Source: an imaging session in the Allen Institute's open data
# A fast-responding sheet, and two pictures that fade toward the surface of visual cortex

In this mouse, the top 300 µm of primary visual cortex divided into three bands that behaved differently. A thin sheet in the middle answered each picture first, and a third of its cells also responded when a picture vanished. Below it, all eight pictures recruited many cells, a minority grew active in the pauses between them, and activity dipped when the mouse stopped for a reward. Above it, six pictures drove cells well and the other two only a third as strongly. Those two were the pictures the mouse most often failed to report.

## The circuit and the experiment

In the textbook account, signals from the thalamus enter primary visual cortex (V1) mainly in layer 4. They pass up to layers 2 and 3, which feed other cortical areas, and down to layer 5, which also reaches subcortical targets. Inhibitory neurons regulate each step.

The animal was a female, nearly seven months old. She carried the calcium indicator jGCaMP8s in excitatory and inhibitory neurons alike, tethered to ribosomes so that it stays mostly in cell bodies. Eight planes, stacked from 40 to 310 µm deep under one 400 µm square of V1, were each imaged 9.5 times a second. They held 3,695 neurons. I call the planes at 79–157 µm the upper tier and those at 234–310 µm the lower tier. Activity is given as percentage change in fluorescence (ΔF/F); where a figure shows it as a fraction, 0.1 means 10%.

For an hour, a natural image flashed for 250 ms every 750 ms, and the mouse earned water by licking when its identity changed. About 4% of flashes were omitted. Five minutes of grey screen came before and after the task, and a short repeated film ended the session. This was a late stage of training, and the mouse detected 175 of 222 changes, with a median reaction time of 0.47 s. She ran for 92% of the task, at a median of 43 cm/s, so these results describe a running animal's cortex.

Most neurons took part. At least one image excited 83% of them by 5% ΔF/F or more, and the typical responsive cell answered two of the eight. At least one image pushed 30% of neurons below their level just before the flash. Such suppression was more common in the lower tier (45% of cells) than in the upper (18%). Only 4% of neurons were suppressed without being excited by any image.

## 1. A thin sheet responds first and also reports disappearance

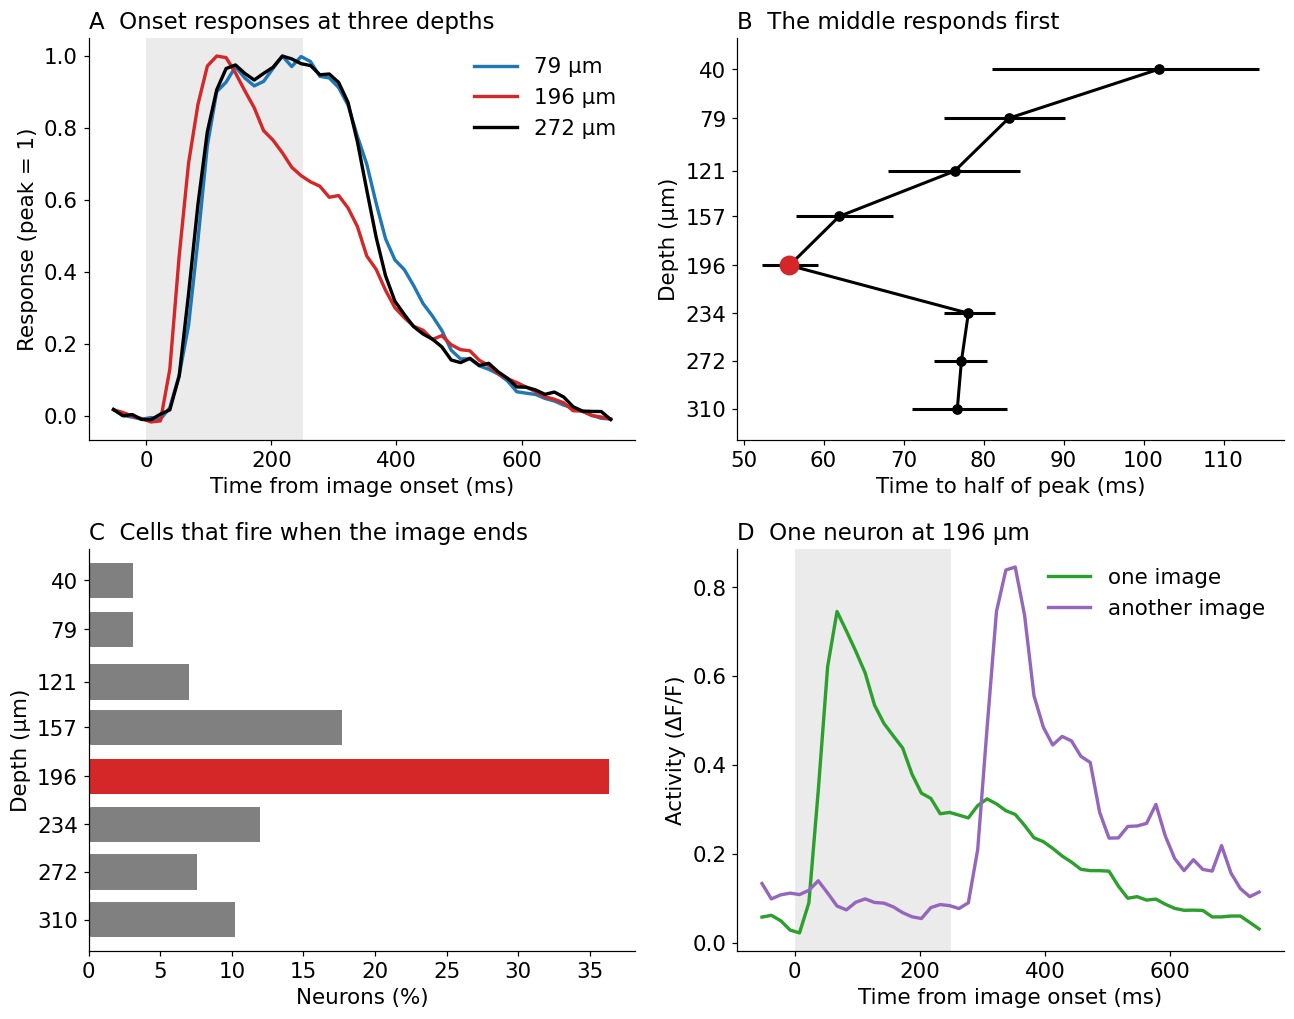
Among promptly responding neurons, those at 196 µm reached half of their peak response 56 ms after an image appeared (panels A and B; grey shading marks the image, bars are 95% intervals). Above them the response came progressively later: 62 ms at 157 µm, 76 ms at 121 µm, 83 ms at 79 µm and about 100 ms in the sparse top plane. Below them the step was abrupt. Cells only 38 µm deeper took 78 ms. Counting slower responders too widens the lead, to 59 ms in the sheet against about 90 ms in the lower tier.

Such fine timing can be measured because thousands of flashes fell at different moments of the imaging cycle. A faint trace of screen light in the recordings showed that the clocks of all eight planes agreed to about 2 ms. The sheet led the cells at 79 and 234 µm for every one of the eight images.

The early cells were also the most transient. By the end of a flash their signal had fallen by a third, while cells at 79 µm and in the lower tier held steady. Then, about 53 ms after the image vanished, many cells in the sheet responded sharply. These offset responses occurred in 36% of neurons at 196 µm, against 18% one plane up, 12% one plane down and 3% at 79 µm (panel C). The 36% figure held in each half of the task, and the responses were the same size during slow and fast running. Offset cells were scattered through the sheet, with no clear patches.

Most were not specialists in endings. Of 306 offset cells at 157 and 196 µm, 246 also responded to an onset, but usually the onset of a different picture (panel D). The same image was best for both in only 1–7% of them, depending on the allowance made for lingering calcium. Chance would give 12.5%, so the two preferences lean toward being opposed.

This is how the classical simple cell should behave. Its receptive field has separate regions that prefer light and dark. A picture that fits those regions excites it on arrival. A picture with the opposite pattern excites it on leaving, because the return to grey is then a change in the preferred direction. The speed, transience and offset responses suggest that the sheet is driven directly by the thalamus.

The surprise is its depth, since layer 4 is usually placed well below 200 µm. The depth labels may understate the true position: cell bodies were already densely packed at 79 µm, and they grew from about 10.5 µm across in the sheet to 12.7 µm in the deepest plane, as if layer 5 were beginning. The sheet could be upper layer 4 or the base of layer 3. No anatomy was available to decide.

## 2. Two pictures fade toward the surface, and the mouse often misses them

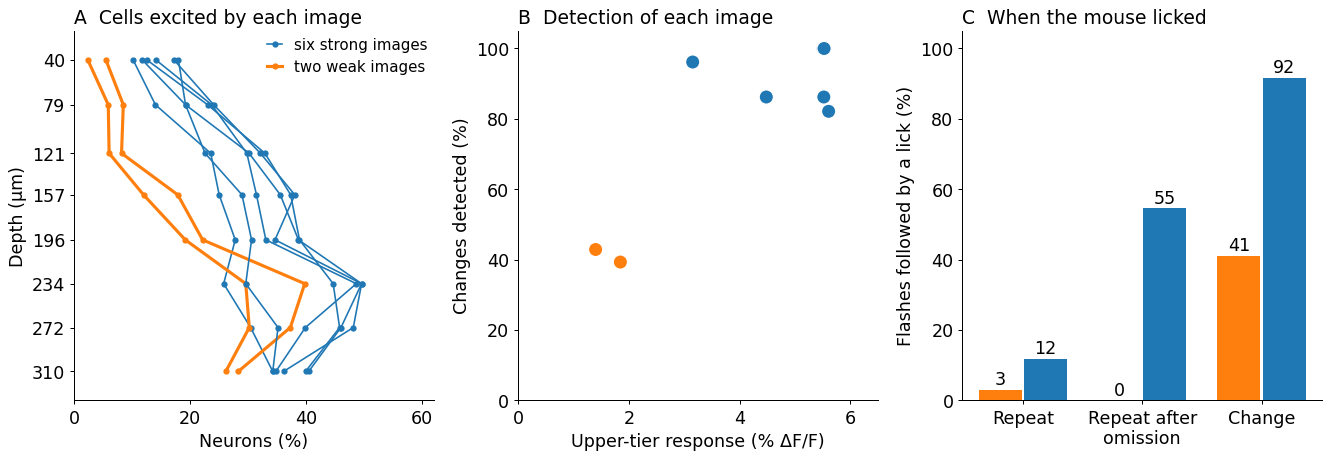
In the lower tier, the eight pictures recruited broadly similar numbers of cells. Toward the surface, two of them fell away from the rest (panel A). Each of these weak images excited about 32% of lower-tier neurons, against 40% for the six strong images. In the upper tier the figures were 10% and 27%. The mean response to a weak image was two thirds of that to a strong image in the lower tier, half in the sheet and one third in the upper tier. Much of the deficit was thus already present in the cells that responded first.

The difference between tiers held at slow and fast running speeds, and when background fluorescence was left uncorrected. It also lasted through the hour, although the weak images lost further ground in both tiers. From the first quarter of the task to the last, their relative response fell from 0.38 to 0.24 in the upper tier and from 0.80 to 0.50 in the lower.

Behaviour split the same way (panels B and C; two images overlap at 100% in B). The mouse reported 152 of 166 changes to a strong image (92%), but only 23 of 56 changes to a weak one (41%). Her mistaken licks followed suit. She licked at 12% of ordinary repeats of strong images and 3% of repeats of weak ones. When a strong image returned after an omission, she treated it as a change on 60 of 110 occasions. When a weak image returned, she never did, in 37 occasions.

Across images, detection followed the responses of the upper tier and the sheet equally well (correlations of about 0.8), and the lower-tier response less closely (0.42). With only eight pictures, this rests on the contrast between the two and the six. Among the six, a larger response did not bring better detection.

Why do these two fade? They may simply have little contrast in the part of the scene that this patch of cortex sees, and a high firing threshold in upper-tier cells would magnify that deficit. The pictures were not available to test this. Upper cells that are harder to drive would also fit the film, which drove a repeatable response in 71% of lower-tier cells but only 27% of upper-tier cells.

My preferred guess is familiarity. As I recall the Allen Institute's image sets, these are exactly the two pictures that this set shares with another training set, so the mouse may have known them far longer. I could verify neither that overlap nor her history. Familiar images are known to evoke less activity in layers 2 and 3 (Garrett and colleagues, eLife, 2020). If the guess is right, experience quiets the upper tier most, and the mouse partly uses the vigour of a response as evidence that something has changed.

## 3. V1 represents the changes that the mouse misses

It would be tempting to conclude that the mouse licks whenever upper-tier activity crosses a threshold. Three observations argue against so simple a rule.

First, the population's activity pattern identified the new picture on all 47 missed changes, and the upper tier alone sufficed. A missed change also evoked about twice the response of a repeat, as a detected one did. Second, for a given picture, the early upper-tier response hardly differed between hits and misses. The difference was 0.2 ± 0.4% ΔF/F (standard error), on a mean response of 8%. Nor were mistaken licks preceded by unusually large responses.

Third, a change to a weak image evoked slightly less upper-tier activity than a mere repeat of a strong image (4.3% against 5.0%). Yet it drew licks more than three times as often.

Some misses were probably just slow decisions, since a lick followed within the next 750 ms on 21 of the 47. The strength of the local response therefore tracks which pictures are hard, but not which trials fail. The deciding variability may lie downstream, or in parts of V1 outside this patch.

## 4. One flash is enough to halve the response

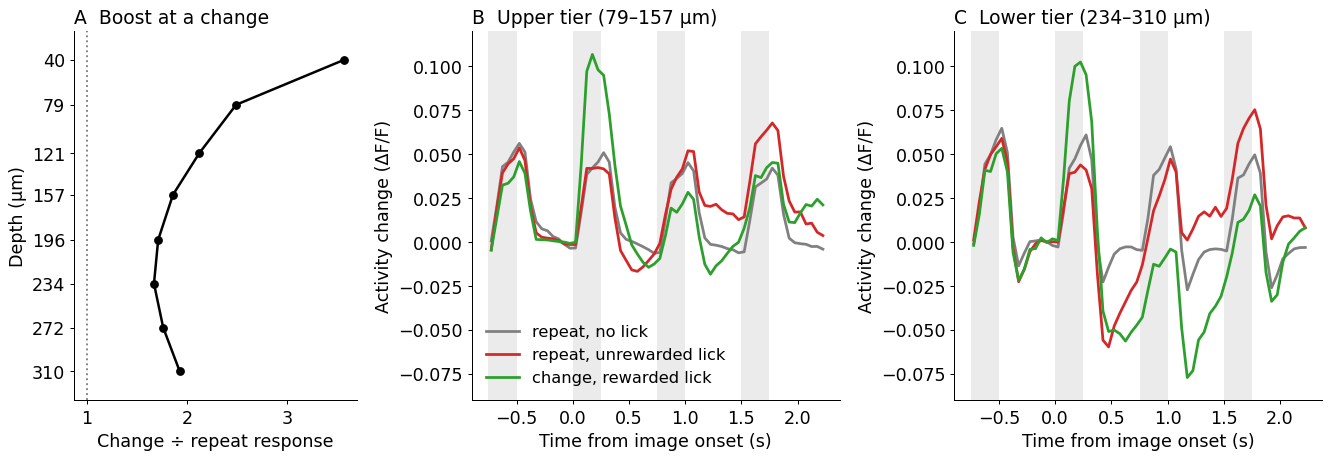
A changed image evoked 1.9 times the response of the same image after several repeats. The boost was present within 150 ms, well before the mouse licked, and it was gone by the second flash. Cells that already liked an image grew by a similar factor, 1.6 to 1.8, whether their usual response was small or large.

The ratio was lowest in and just below the sheet, at 1.7. It rose to 2.5 at 79 µm and 3.6 in the top plane (panel A). The absolute increase was similar at all depths, at 3–5% ΔF/F. Superficial cells thus stand out because they respond so little to repeats.

An omission, which lengthens the pause from 0.5 to 1.25 s, raised the next response 1.4-fold although the picture was unchanged. This points to adaptation that sets in with one flash and recovers over seconds, such as depression of the synapses just used. Adaptation compounded across successive synapses would explain the gradient toward the surface. Its partial recovery may also be why a strong picture returning after an omission so often fooled the mouse.

## 5. The lower tier dips as the mouse stops for a reward

After a rewarded lick, the mouse braked from 43 to about 7 cm/s, and the tiers parted ways (panels B and C above). Between 0.45 and 1.5 s after the change, lower-tier activity sank 4.2% ΔF/F below its level on ordinary flashes, while the upper tier sank by about 1% or less. Clear suppression appeared in 36% of lower-tier and 11% of upper-tier cells.

The most active quarter of the lower tier lost 10% ΔF/F and the quietest quarter almost nothing. That looks more like a loss of firing than like tissue moving out of focus. The most active quarter of the upper tier also lost 6%, so the tiers may differ partly in how much activity they have to lose.

The image change alone did not cause the dip, because it was nearly absent on 24 misses without licking. Movement explains part of it. Unrewarded licks, for which the mouse also braked, produced an equally sharp initial dip, but activity recovered by the next flash. When she slowed as much for such a lick as for a reward, the suppression was about half as large.

The dip did not last as long as the drinking. Between 2.25 and 3 s after the change, the lower tier was back slightly above its usual level. The mouse was still licking five or six times a second, but had sped up to 27 cm/s.

Lower-tier cells may therefore depend on a drive linked to running, which is withdrawn when the animal halts. A brief reward signal may add to this, and electrical recordings in this task have found mainly suppressive activity around reward (Frontiers in Behavioral Neuroscience, 2026; PMC13752079). Here reward came together with stopping and licking, so their effects cannot be fully separated.

## 6. Cells that fill the gaps are mostly deep

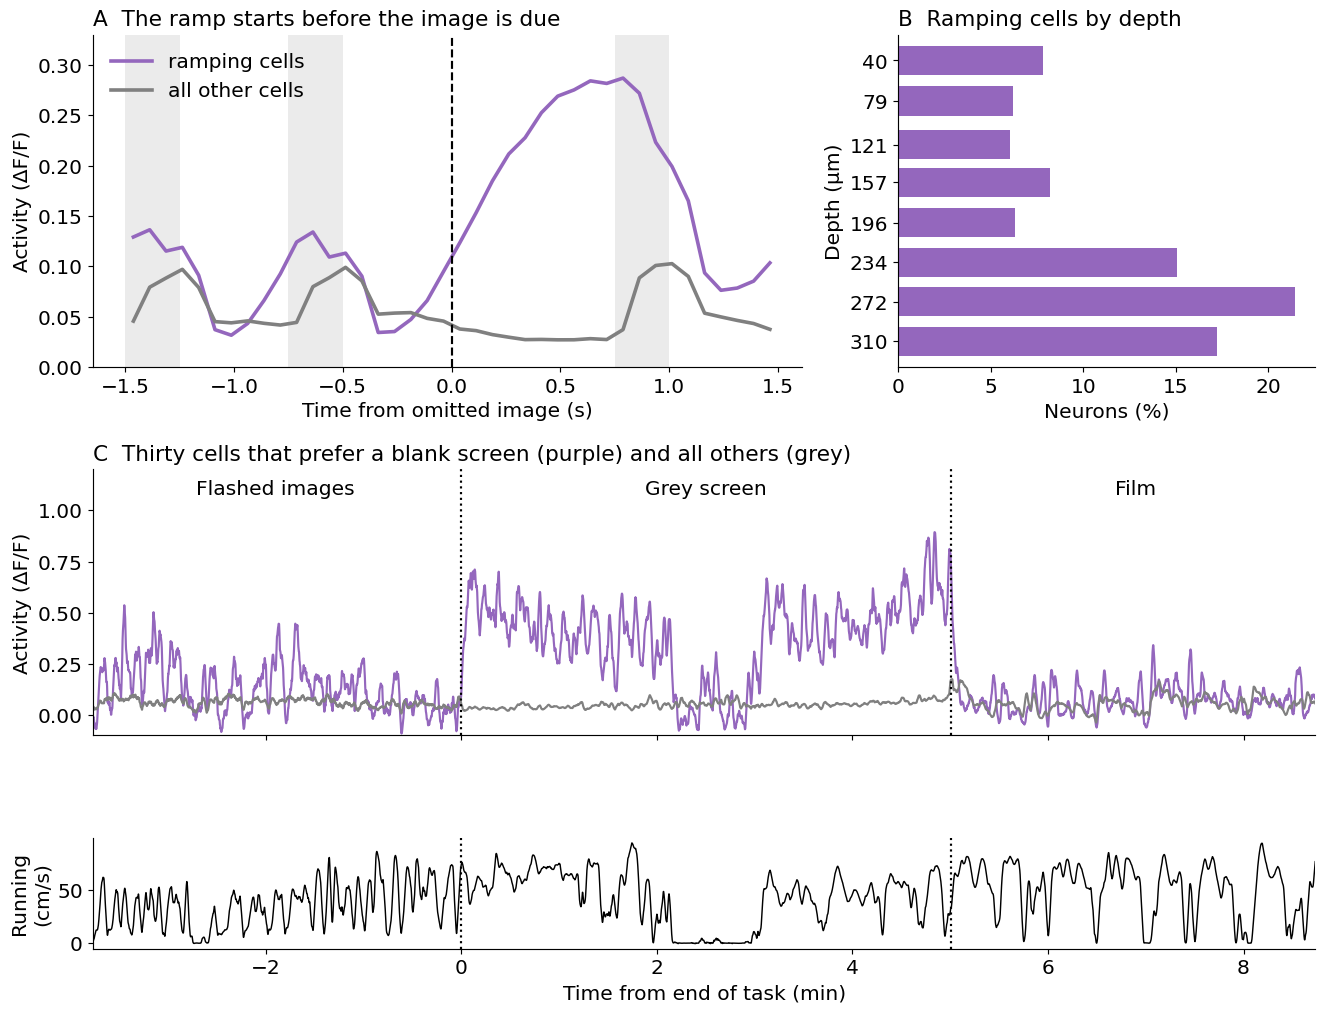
When a flash was omitted, 397 neurons (11%) climbed to a higher level of activity. Ordinary flashes put to the same test yielded under 1%. These ramping cells made up 18% of the lower tier and 7% of the upper tier (panel B).

They did not wait for the omission. Some 86% were already rising before the picture was due, and they began the same climb in ordinary gaps, until the next flash cut it short (panel A, from omissions not used to pick the cells). The rise steepened smoothly through the expected time, from 28% to 40% ΔF/F per second, then levelled off. It was the same size whether the mouse ran slowly or fast.

The simplest mechanism is recovery from inhibition left by each flash. Consistent with this, the more a cell rose during omissions, the more it favoured the long grey screen after the task, when no picture was due (rank correlation 0.54). Electrical recordings likewise show visual cortex ramping through omissions without a distinct response at the expected time (Science Advances, 2025; PMC12094227).

The gap did retain information. In the second half of an omission, estimated firing across the population identified the preceding picture 71% of the time, against 12.5% by chance. But the pattern hardly resembled the response to that picture (correlation 0.09). The cortex held an aftereffect specific to the image, some of it perhaps lingering calcium, with little sign that it was filling in the missing picture.

Inhibitory neurons that express vasoactive intestinal peptide (VIP) are known to ramp during omissions of familiar images, and hardly at all for novel ones (Garrett and colleagues, 2020). The ramping cells here seem too numerous and too deep to be VIP cells alone. Their ramps were as large after strong images as after weak ones, which gives the familiarity guess no support. Nor does it refute it, since the 2025 electrical recordings found the opposite dependence, with steeper ramps for novel images.

## 7. Thirty cells prefer running in front of nothing

Thirty cells, under 1% of the population and spread over all eight planes, came alive when the task ended (panel C above). They were the extreme of a continuum, in which about a hundred cells gained at least 10% ΔF/F. While the mouse ran facing the grey screen, the median activity of the 30 was 41% ΔF/F, against 14% during the task. When the film began it collapsed to 6%, although she kept running at much the same speed. They had also been active on the grey screen before the task (23%), a period not used to pick them, so slow drift does not explain the preference. Twenty-four of them were ramping cells.

A blank screen was not sufficient. Midway through it, the mouse stood and licked for about 45 s. The cells fell to roughly 2% and resumed when she ran again. This was a single long pause, and the cells scarcely tracked speed while she was running, so they may follow a general active state.

Excitation during locomotion combined with suppression by contrast is a known signature of VIP neurons (Millman and colleagues, eLife, 2020). These inhibit other inhibitory cells and are thought to raise sensitivity to faint stimuli. Some of the 30 may belong to that class, but their identity was not measured.

## 8. Spontaneous activity carries a faint imprint of image preferences

On the grey screen, neurons that liked the same pictures fluctuated together, but only slightly. With running and population-wide fluctuations set aside, their correlation averaged 0.008 before the task and 0.010 after it. Pairs with opposed preferences averaged just below zero. Only cells more than 30 µm apart were compared, so shared light is an unlikely cause.

The patterns that distinguish the eight images accounted for 0.8% of spontaneous variance before the task and 1.1% afterwards. That is four to six times the share for shuffled patterns, but still very little. Even the moment on the grey screen that most resembled an image response fell well short of a typical real flash.

Similarly tuned cells probably share inputs or connect preferentially, which would bias their spontaneous activity in this way. The bias existed before the task's first picture. In this running mouse there was no clear replay of a whole image, though quiet rest was barely sampled.

## What one session can say

The differences between depths are the firmest results, because all planes saw the same flashes under the same behaviour. They nonetheless come from one patch of cortex in one mouse. Layer names, cell classes and mechanisms are inferences. Arousal was tracked only through running and licking, and eye movements were not examined. The main open question is whether the two faded pictures are faint or merely well known. Following the same cells over further weeks of training, to see whether the other six fade too, would help tell the two apart.

